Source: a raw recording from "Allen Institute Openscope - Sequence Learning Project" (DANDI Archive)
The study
Head-fixed mice on a running wheel passively watch three 2 s greyscale natural movie clips (A, B, C) while several visual cortical areas are imaged by two-photon microscopy, before, during and after training on the fixed order A-B-C. The collection was made to ask whether cortical neurons come to predict a learned sequence, and whether this is common to several areas.

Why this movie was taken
It is one of many recordings, an excerpt (repeats 114-124 of 500) about 11 min into a training session; two earlier training sessions are on record. Awake male mouse 703100, 139 days old, Cux2-CreERT2;Camk2a-tTA;Ai93; V1, 273 µm deep. GCaMP6f in upper-layer excitatory neurons brightens when a cell fires. Left: fluorescence. Right: the same field as dF/F against each pixel's median in this clip, black 0% to white +56%, so a steadily bright cell is dark there; flickering speckle is noise. 142 frames, about 0.42 s apart, 0 to 59.25 s; 1.17 µm pixels. Clips run back to back: A starts at 2.7 s and about every 6 s after, B 2 s later, C 4 s later. Running averages 5 to 29 cm/s per 3 s bin, lowest at 27-30 s. Four raw frames are averaged per frame, smoothed and motion-corrected by the authors; single spikes cannot be resolved. No bleaching correction; the view may be rotated or mirrored.

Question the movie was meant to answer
Which cells in this V1 field change brightness, when, and does their activity bear any consistent relation to the clips, the sequence or running?

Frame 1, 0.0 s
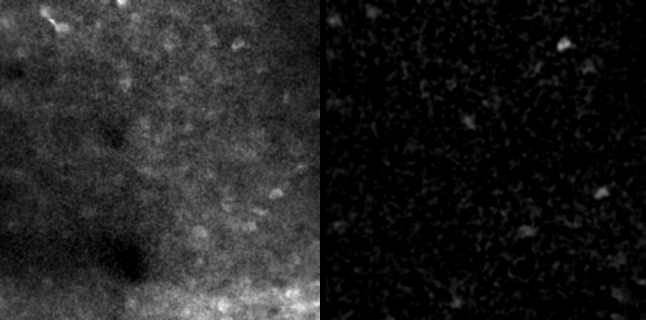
This is a patch of mouse primary visual cortex at 273 µm, probably in layer 2/3, where excitatory pyramidal neurons combine thalamic and layer 4 input with local, feedback and running-related signals. Spikes open voltage-gated calcium channels, and GCaMP6f brightens as it binds the calcium that enters. Because the indicator decays over hundreds of milliseconds, each cell's brightness reports recent firing rather than single spikes. The diffuse glow between somata comes from labelled dendrites and axons plus out-of-focus cells, and the dark patches are probably blood vessels or their shadows. The experiment asks whether cells follow particular clips, their learned order, or the animal's running.

At this moment clip B is about 1.3 s in, and the population is sparsely active, as is typical of upper-layer cortex. Two compact somata, well apart on the side away from the large dark patch, stand clearly above their own medians, so they have probably fired recently. A few others, including a broader soma between the second of these and the large dark patch, are only weakly raised. The bright pair of bodies joined by a thin process stays mostly dark in dF/F: its brightness is near its usual level, perhaps from high indicator content or sustained calcium. One frame cannot tie any cell to clip B.

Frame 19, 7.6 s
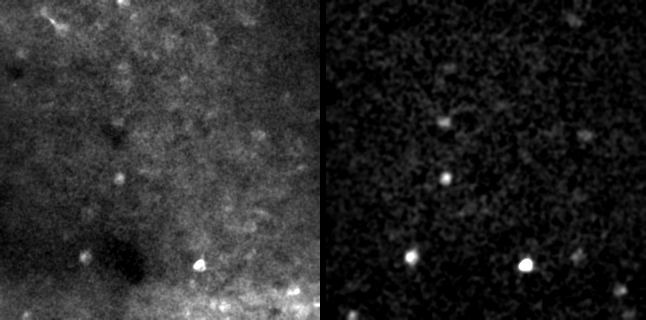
The network hands activity from one small set of pyramidal cells to another instead of brightening together. The two somata that led at the start dim within about a second, consistent with firing stopping and calcium being cleared. One body of the bright pair rises late in C, so it is not simply static, and it bursts again about 0.7 s into B. During A, a soma on the side away from the large dark patch brightens; it is strongest from 4.2 s, late in A, to 5.0 s, early in B, and dim by 5.5 s, so its firing probably spanned the A–B change.

Now, about 0.9 s into C, several scattered somata are active, including a strong one on each side of the large dark patch. One of these was already at full strength at 6.7 s, within a frame of C onset, so late-B drive or a very prompt C response could have started it; the other rises only at 7.1 s, inside C. Neither was bright in the previous C, which argues against a reliable C response. A soma between the two dark patches, faintly raised late in B, is different: it also brightened 1.0 s into the previous C, at 1.7 s. Two passes are suggestive only; running or spontaneous firing remain possible.

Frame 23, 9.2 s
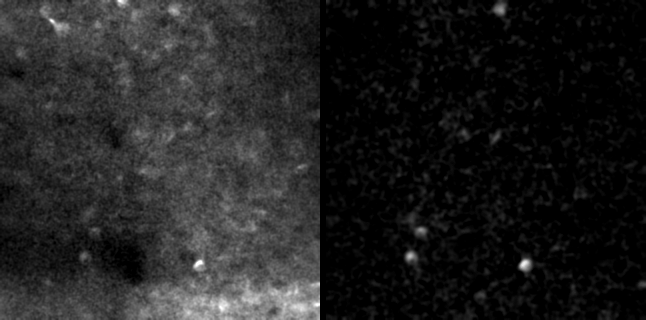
The pyramidal cells active in clip C switch off at different speeds, so the population changes gradually across the C-to-A change at 8.7 s. The soma next to the small dark patch climbs to a peak at about 8.0 s, roughly 1.3 s into C, and is down to about a quarter of it by 8.8 s. The soma between the two dark patches drops sharply between 8.0 and 8.4 s, a fall fast enough to fit a brief burst followed by calcium clearance.

The two strong cells flanking the large dark patch fade more slowly and are still raised 0.5 s into A. Since all these cells carry the same indicator, the slow pair probably kept firing at a falling rate, although a larger calcium load or stronger buffering could also prolong their signal. Their brightness in A therefore need not be a response to A.

Two other somata brighten at 9.2 s, one beside the large dark patch and one at the opposite edge of the field. They are candidates for early-A responses, but neither fires only there: the first was also bright at 0.8 s, just after C began, and the edge cell was raised around the A–B change near 5.0 s.

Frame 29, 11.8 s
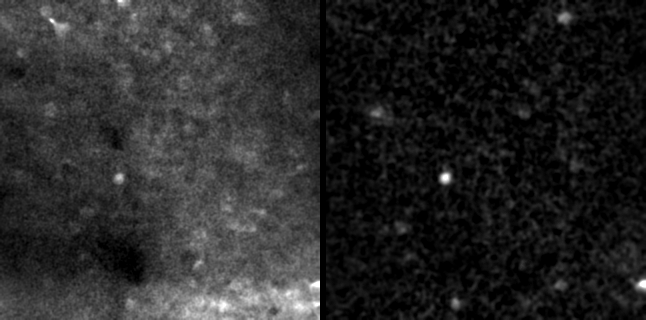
The pyramidal cells active across the C-to-A change fall quiet, and a new small group fires about 1 s into B. Both early-A candidates are gone by 10.5 s, so they give brief signals rather than lasting through the clip. The stronger cell beside the large dark patch dims until 10.5 s, then rises again modestly at 10.9 s. That small rebound fits renewed firing better than slow calcium clearance alone, at least for this late phase.

During A, a soma far from the large patch is prominent only at 10.1 s, while one next to the small dark patch is raised at 10.1 and 10.5 s, probably reflecting short bursts. After a lull, the soma between the two dark patches jumps from barely visible at 11.3 s to very bright at 11.8 s, probably a fresh burst. If it is the cell that dropped at 8.0–8.4 s in C, it is not selective for one clip. A cell at the field's edge also brightens sharply, though motion there could contribute. One pass cannot assign either to B.

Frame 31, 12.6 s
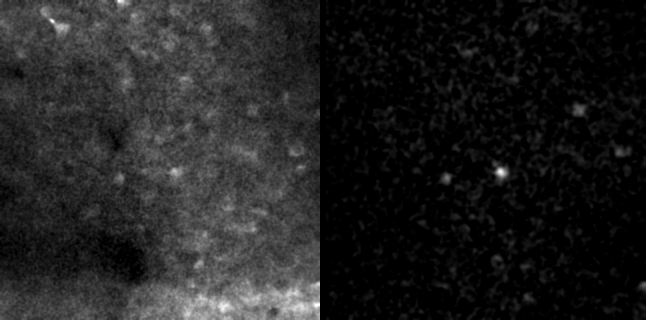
Firing passes to yet another small group as B ends, while the earlier burst decays. The soma between the two dark patches falls from its 11.8 s peak to moderate at 12.2 s and faint by 12.6 s, as expected if a brief burst ended and calcium was then cleared. The field-edge cell dims over the same steps, which fits a calcium transient but does not exclude motion.

At 12.2 s several other somata rise weakly. One far from the dark patches lights as a ring, because GCaMP is largely kept out of the nucleus; it is still weakly raised at 12.6 s, while two beside the large dark patch have nearly faded. A soma near the centre of the field then jumps from background to strong within one frame, probably a burst, and another farther out rises modestly. Both rise before C is due at 12.7 s, so late-B drive, anticipation of C and spontaneous firing all remain possible.

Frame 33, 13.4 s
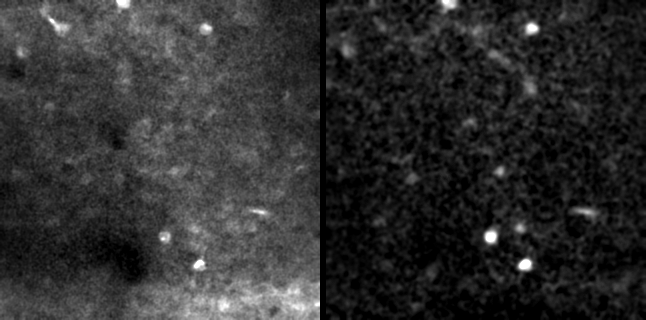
Clip C begins at 12.7 s, and a stronger group of pyramidal cells fires soon after, in two steps. By 13.0 s two widely separated somata jump from near background to very bright and stay so at 13.4 s; a third, on the dark-patch side of the field, is raised only at 13.0 s. One of the two, on the open side of the large dark patch, is the cell that also switched on in the first half second of the previous C, at 7.1 s, so it is now an early-C candidate. By 13.4 s another soma beside that patch ignites from background and a field-edge cell brightens. This timing suits visual drive from C, the later cells perhaps following later clip content or local recurrent input, but two passes cannot exclude running or chance.

The central soma that rose before C stays bright at 13.0 s, then drops, so C's first second did not sustain its firing.

A thin, elongated structure brightens over both steps, probably a dendrite carrying calcium. The diffuse signal also rises clearly at 13.4 s, probably neuropil activity, though a small depth shift could contribute.

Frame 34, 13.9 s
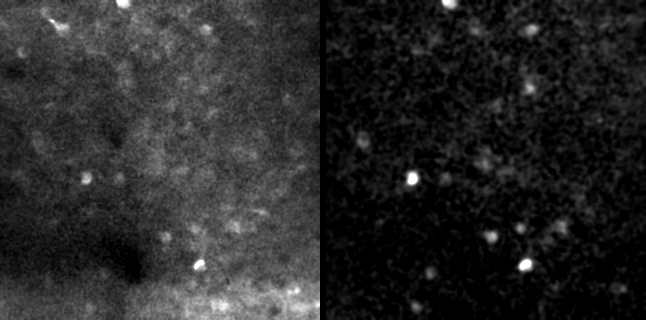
Clip C is now about 1.2 s in, and firing passes to another pyramidal cell while most of the early responders quieten. A soma about 40 µm from the between-patches cell, on the side away from the field's centre, is modestly raised at 13.4 s and becomes very bright within one frame, as expected from a burst. The between-patches cell itself is only faint, so it does not repeat the strong signals it gave about 1 s into C at 1.7 and 8.0 s. Two neighbours have therefore fired at a similar point in different C presentations. Shared C-related input that recruits different cells from pass to pass could explain this, but so could chance.

The soma that ignited beside the large dark patch has already dimmed to moderate, as has one of the two that rose at 13.0 s, so their firing has probably stopped or slowed. The other, farther beyond that patch, stays bright, probably with continued firing. The elongated process has nearly faded, so its calcium rise was brief, though a depth shift could contribute. A ring-shaped soma rises weakly near the field's edge.

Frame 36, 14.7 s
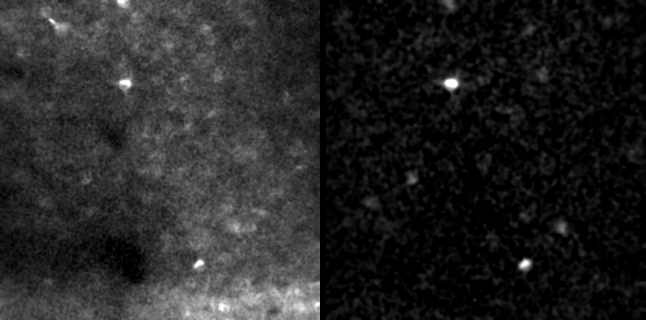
Clip C's active group falls nearly silent by the change to A at 14.7 s, while one pyramidal cell fires hard. A soma above the small dark patch is weakly raised at 14.3 s, then becomes the brightest cell in dF/F by 14.7 s, probably as a burst builds. Faint extensions from it suggest calcium in the proximal dendrites. Because its rise starts about 1.6 s into C, onset of A cannot have triggered it; late-C content, anticipation of A, running or spontaneous firing remain possible.

The neighbour of the between-patches cell dims at 14.3 s and is faint by 14.7 s, so its 13.9 s signal was a short burst followed by calcium clearance. The cell beyond the large dark patch stays very bright to 14.3 s and only then dims, so it probably kept firing longer through C. The field-edge cell and most weakly raised somata fade too, leaving activity sparse again.

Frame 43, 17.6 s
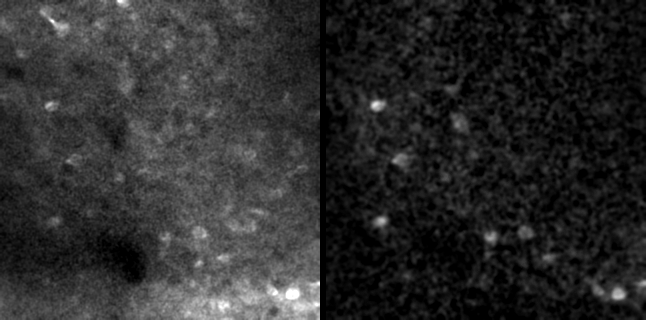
Clip A runs from 14.7 s with little overlapping firing, then a broader group of pyramidal cells becomes active about 0.9 s into B. The cell beyond the large dark patch partly recovers at 15.1 s before fading, so its firing probably outlasted C. The soma above the small dark patch disappears by 15.5 s yet returns moderately at 16.0 s. A second burst is likely, although a brief depth shift could have hidden it. Two other somata appear briefly in A, at 15.5 and 16.0 s; both also rose at nearly the same points of the previous A, at 9.7 and 10.1 s, which makes them candidates for A-related input.

The field is nearly quiet at 16.8 s, just after B begins. A lone soma then flashes beyond the large dark patch at 17.2 s and is weak by 17.6 s, when several widely separated somata rise together with the diffuse signal. Shared visual or running-related input could recruit neuropil and cells together, but a depth shift could inflate this rise. The soma between the dark patches is not clearly active yet; its earlier jump came about 1.1 s into B, so this is no failure.

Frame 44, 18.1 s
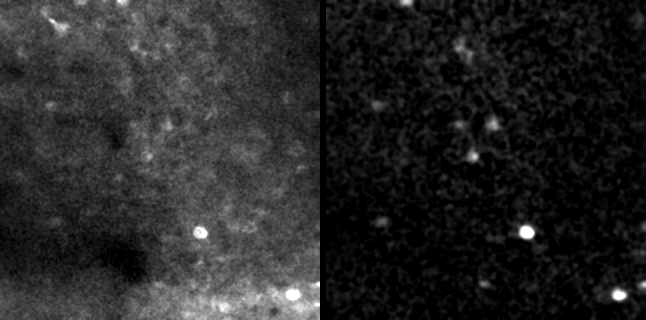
About 1.4 s into B, firing concentrates in a few pyramidal cells while most of the group seen at 17.6 s falls silent. A soma beyond the large dark patch jumps from a modest ring to one of the brightest cells, probably because a burst added to calcium already rising. A cell nearer the field corner stays very bright, which fits continued firing. Two somata on the opposite side dim to weak signals and a third disappears, as expected once short bursts end.

Three small somata near the small dark patch are now raised, and the broad glow there at 17.6 s is gone. Several cells faded together as these appeared, so a small depth shift could explain part of this turnover, but hardly the single cell's large jump.

No soma between the dark patches reaches the level seen at 11.8 s, 1.1 s into the previous B, so that burst was probably not reliably driven by B.

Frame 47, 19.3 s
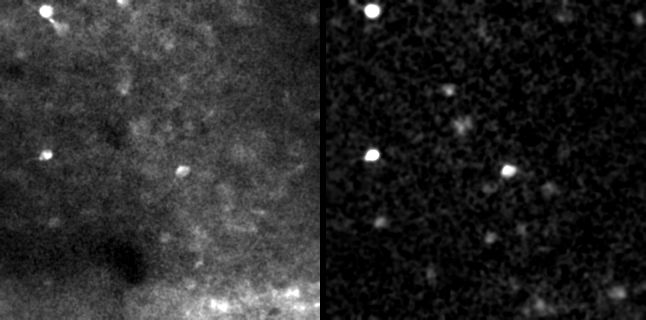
Firing passes to a new set of pyramidal cells as B gives way to C at 18.7 s, with each cell starting at a different time. The two cells that dominated mid-B drop to weak signals by 18.5 s, probably as bursts ended and calcium cleared. Because the cells near the small dark patch also dim then and partly return at 18.9 s, a brief depth shift may have exaggerated the fall. Two somata beyond the large dark patch rise late in B and fade by 19.3 s.

One body of the bright pair starts rising at 18.5 s and is very bright at 19.3 s, so C onset cannot explain its first rise, though C may add to it. A soma on the far side of the small dark patch from the field's centre ignites at 18.9 s and strengthens, which suits visual drive from C. A central soma, faint beforehand, jumps 0.6 s into C. It lies against, but is not, the central cell that fired before the previous C, so adjacent cells here differ in timing. The cell that fired early in the two previous C presentations, beyond the large dark patch, stays quiet, so its early-C response is not reliable.

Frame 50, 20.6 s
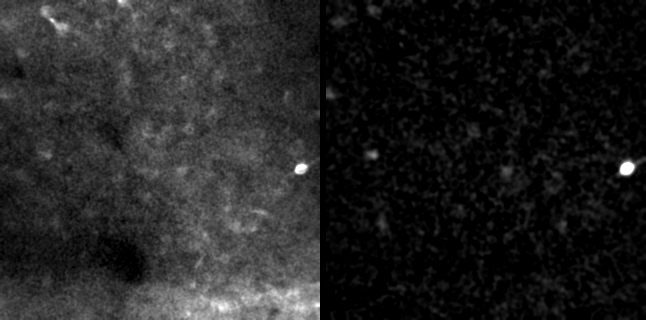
The population goes nearly silent in late C while one pyramidal cell near the field's edge fires hard. That cell is faint at 20.2 s and by far the brightest at 20.6 s, probably after a burst; a thin extension suggests calcium in a proximal dendrite. It rises before A is due at 20.7 s, so A onset cannot have driven it. No soma above the small dark patch brightens as one did late in the previous C, so that earlier burst was not reliably tied to this point.

The early responders decline over about a second, as expected when firing slows and calcium is cleared. The body of the bright pair falls fastest, while the central soma and the one beyond the small dark patch fade more gradually.

At 19.8 s, 1.1 s into C, the soma between the dark patches rises moderately, then fades. Having also fired near this point at 1.7 and 8.0 s, it has now done so in three of four C presentations, missing the previous one, when its neighbour fired instead. This strengthens the case for C-related timing, but its B burst at 11.8 s argues against selectivity.

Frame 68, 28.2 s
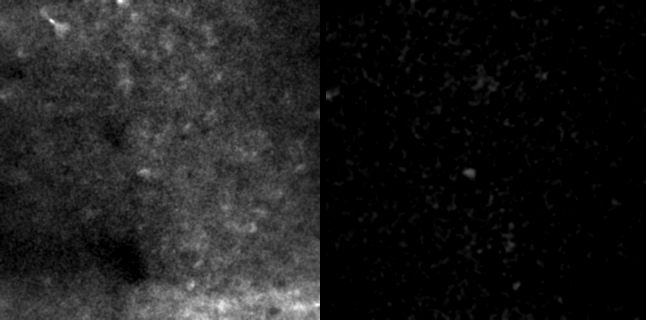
The V1 population stays sparse through A, with brief single-cell signals, and one pyramidal cell is then active in both B and C. The soma between the dark patches is already strong at 23.5 s, 0.8 s into B, is still bright at 24.4 s, falls by 25.2 s, then fires harder 0.9 s into C and is almost gone at 26.9 s. The dip makes two separate bursts likely, one in B and one in C. It has now been active in four of five C presentations and silent in every A, so a C-related bias is plausible; the B burst could be a response to B or anticipation of C.

A soma at the field's edge, raised across the A–B change near 5.0 s, rises again from 22.7 to 23.1 s as B begins. It also flashes at 21.4 s in A, so B onset is not its only trigger.

The hard-firing edge cell is weak by 21.9 s and not raised at 26.9 s, so its late-C burst did not visibly recur. A soma beyond the large dark patch peaks 1.3 s into C and is still raised 0.2 s into A, from firing begun in C.

At 28.2 s only one neighbour of the between-patches cell is clearly raised. Running is lowest around now, which may contribute to the quiet, but 21.9 s, also mid-A, was similarly quiet.

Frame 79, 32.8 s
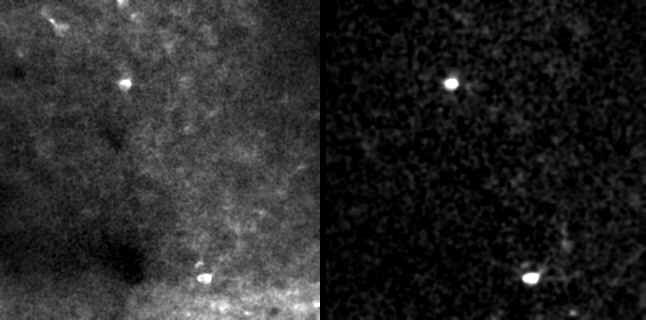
The population stays sparse into B, then a tight cluster of pyramidal cells beside the large dark patch fires in turn. One edge soma flashes 0.3 s into B and is gone by 29.8 s; it is the cell raised around the A–B changes near 5 and 23 s, so early-B timing gains support. One cluster cell rises at 30.3 s; its neighbour is very bright 0.4 s into C, with a short process that is probably a calcium-filled dendrite, then dims by 31.9 s. This neighbour also switched on early in C at 7.1 and 13.0 s. A third, adjacent soma is intense at 32.8 s. Shared local input or recurrent excitation could explain this, but so could chance.

The soma above the small dark patch, probably the cell active at 14.7 s, is very bright at 32.8 s. It begins to rise at 32.4 s, so late-C input or anticipation is likelier than A onset; its absence at 20.6 s shows low reliability.

At 31.9 s, 1.2 s into C, the neighbour of the between-patches cell is moderately raised, at the point in C where it burst at 13.9 s. The between-patches cell stays quiet in both B and C, as it mostly did in that earlier C. The quiet start of B overlaps the slowest running, but C was also livelier in earlier repeats, so running is not separable.

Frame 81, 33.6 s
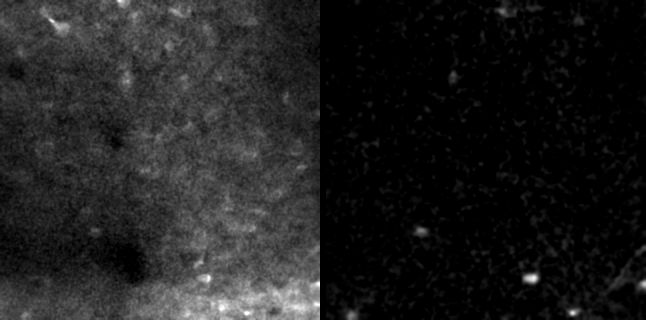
Clip C's last two strong pyramidal cells wind down at different speeds as A reaches about 0.9 s, and little firing replaces them. Above the small dark patch, a second soma touching the bright one lights up at 33.2 s while the first fades, so firing probably passes between two adjacent cells; by 33.6 s only the second is faintly visible, and A has sustained neither. The soma beside the large dark patch stays very bright at 33.2 s and is moderate at 33.6 s, which fits a larger calcium load or firing that lasted longer.

A soma on the other side of the large dark patch, toward the small one, rises by 33.2 s and persists. It is the cell that brightened 0.5 s into A at 9.2 s, so it remains a candidate for early-A drive, though not every A has shown it.

At 33.6 s a thin, straight process and several edge somata appear while the diffuse signal drops. The process is probably a calcium-filled dendrite or axon, but a small depth shift could contribute, so its appearance and the final dimming may be exaggerated.

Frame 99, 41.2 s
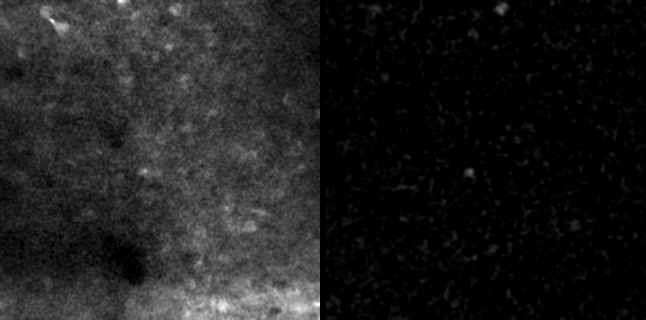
Activity rises again in clip A, which is therefore not always quiet. A starts at 38.7 s, and four modestly raised pyramidal cells on the side away from the dark patches probably began firing in late C. By 39.9 s two remain raised, after strengthening within A, and two have faded, while strong bursts light one soma beside the large dark patch and another near the small one. All are weak or gone by 41.2 s. The cell near the small patch is a neighbour about 30 µm from the between-patches cell, which stays silent in this A as in all earlier ones.

The between-patches cell instead fires 1.0 s into C, at 37.8 s, after only a weak late-B signal. In the tight cluster, the cell with the short process fires 0.7 s into the same C at 37.4 s, repeating its early burst in the previous C, while its neighbour has decayed. Two cells thus recur in C, one early and one later.

The edge soma linked to B onset is very bright 0.2 s into B at 34.9 s and weakly raised 0.5 s into the next B. It was faintly raised at 33.6 s, so late-A drive or anticipation of B remain alternatives to a response to B itself.

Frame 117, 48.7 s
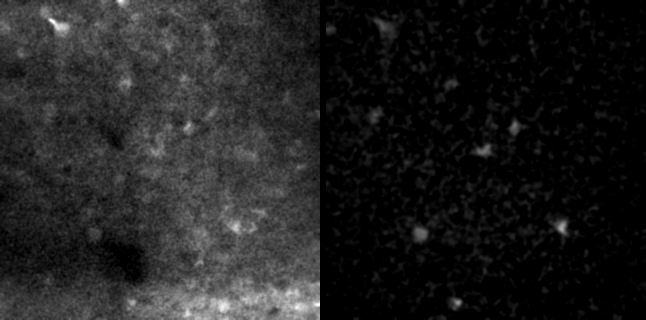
One pyramidal cell lights its dendrites about 1 s into A, the clearest event in a run of single strong bursts. At 45.8 s, one body of the bright pair, the joining process and several long branches brighten together within one frame, then fade through B. Branches radiating from this body mark it as a soma whose dendrites filled with calcium, as expected if strong firing back-propagated into them; the joining process is probably one of these dendrites.

Before that, the between-patches cell fires twice. It climbs from 41.6 s, 0.8 s into B, to a peak 0.3 s before C, falls by 43.3 s, then bursts again 1.0 s into C and is gone by 45.0 s. This nearly repeats its pattern near 23.5–25.6 s, so separate B and C drive, or anticipation followed by a C response, gains support. In the next B it rises moderately at 48.3 s but has cleared by 48.7 s.

A field-edge cell is intense 1.0 s into C, with a thin process that is probably a calcium-filled dendrite. It stays bright 0.3 s into A, then is gone by 46.2 s. The edge soma linked to B onset rises again 0.3 s into B, at 47.1 s.

Of the modestly raised somata at 48.7 s, at least one began in late B; the others appear within a frame of C onset, so their trigger is unclear.

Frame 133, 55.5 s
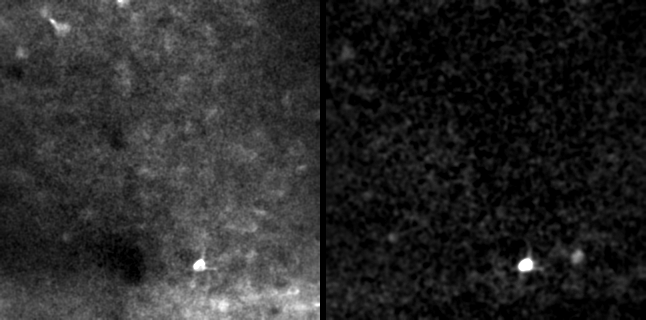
The C-linked pyramidal cells fire again, separated by mostly sparse activity. By 50.0 s, 1.3 s into C, the soma between the dark patches is bright again. Its brief late-B signal had cleared by C onset, so this C firing is a separate burst and does not require sustained firing from B. One of the other somata already raised at 48.7 s is brighter too; both have faded by 50.8 s.

In the bright pair, one body rises first at 50.4 s, in late C, and the other body and the joining process follow at 50.8 s. Firing that begins in late C is therefore likely for the first, whereas the second could reflect late C or A onset. At 53.4 s, in B, the first body brightens mostly alone, so the two can be active separately.

The edge soma linked to B onset rises again at 52.9 s, as B begins. Late in B another soma fires strongly from 54.2 to 54.6 s, and the between-patches cell is weakly raised, but not 0.8 s into C. Instead, a soma beside the large dark patch is intense, with short processes that are probably calcium-filled dendrites. It is the cluster cell that fired early in C at 31.1 and 37.4 s; its recurrence supports early-C drive, but its absence at 50.0 s shows the response is not reliable.

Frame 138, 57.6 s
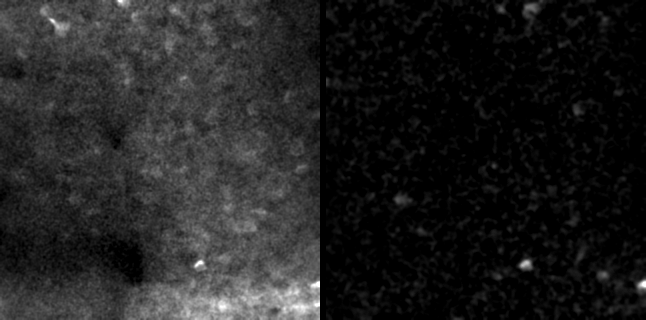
The early-C burst beside the large dark patch winds down in two phases as C gives way to A at 56.7 s. The soma's short processes fade first, by 55.9 s, as expected because thin dendrites usually clear calcium faster than somata. The soma stays very bright to 55.9 s, drops steeply by 56.7 s, then holds a moderate level through 0.9 s into A. That plateau suggests continued low-rate firing, though slow clearance from a large calcium load is possible.

The neighbour of the between-patches cell rises moderately 1.2 s into C, persists to 1.6 s and is nearly gone by A onset. It fired at the same point of C at 13.9 and 31.9 s, so its timing is C-linked but occasional. The between-patches cell gives no clear response in this C, as in those two earlier ones, so the two neighbours have tended to fire in different presentations of the same clip.

A field-edge cell ignites 0.4 s into A and strengthens by 57.6 s, the population's only strong new signal. Early-A drive could explain it, but so could spontaneous firing, running or edge motion.

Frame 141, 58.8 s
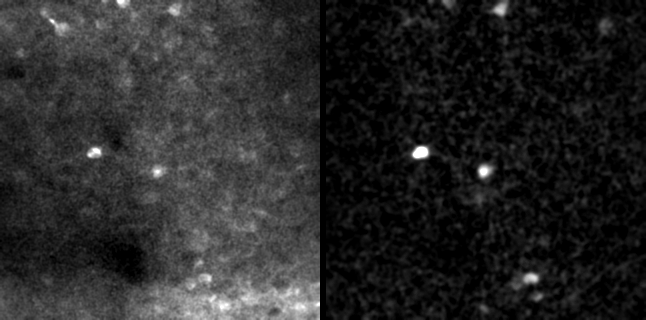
Firing shifts in late A from the early responders to two pyramidal cells near the small dark patch. The first is weakly raised 1.3 s into A, strong by 58.4 s and strongest at 58.8 s. The second rises from background at 58.4 s and also strengthens, probably as bursts build. B is due only at 58.7 s, so it cannot have started either cell; late-A input, anticipation of B, running or spontaneous firing could. Cells near that patch also fired late in A around 10 and 40 s, but those were other cells, so this is no repeat of one cell's response.

At 58.8 s, as B begins, the edge soma linked to B onset brightens from background. It has now done so within about half a second of most B onsets in this movie, the most regular link to the sequence of any cell here.

The cluster soma's plateau collapses by 58.0 s, which favours firing that stopped over slow calcium clearance, although a depth shift could contribute. An adjacent ring-shaped soma, at most faint at 58.4 s, brightens by 58.8 s, again too early to credit B confidently.

The early-A field-edge cell fades, while a cell at another edge peaks at 58.0 s and declines.

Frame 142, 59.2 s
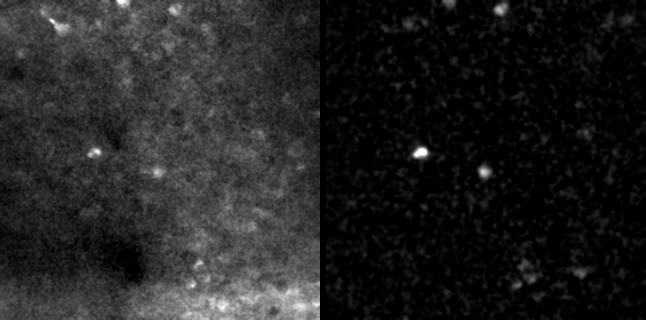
The late-A group winds down 0.5 s into B, and B has recruited no strong new pyramidal cell apart from the edge soma that usually brightens at this point, which is slightly dimmer than at 58.8 s. Of the two cells near the small dark patch, the first stays very bright but is about a third below its peak, and the second falls to moderate. Both probably slowed or stopped firing around the A-to-B change, so B's onset did not visibly boost them.

The soma beside the large dark patch drops from clearly raised to a faint ring in one step. That fits a brief burst and fast calcium clearance, though a small depth shift could contribute, as weak glow appears in its neighbours. A cell at another edge still fades slowly.

Over the clip, these V1 cells fire sparsely, in changing combinations, but a few keep a consistent place in the sequence. The edge soma rises at eight of ten B onsets, the between-patches cell fires about 1 s into seven of ten C clips and in several B clips but not in A, and one cluster cell fires early in five of ten C clips. Timing alone cannot separate a clip response from prediction in a fixed order, and ten repeats are few.

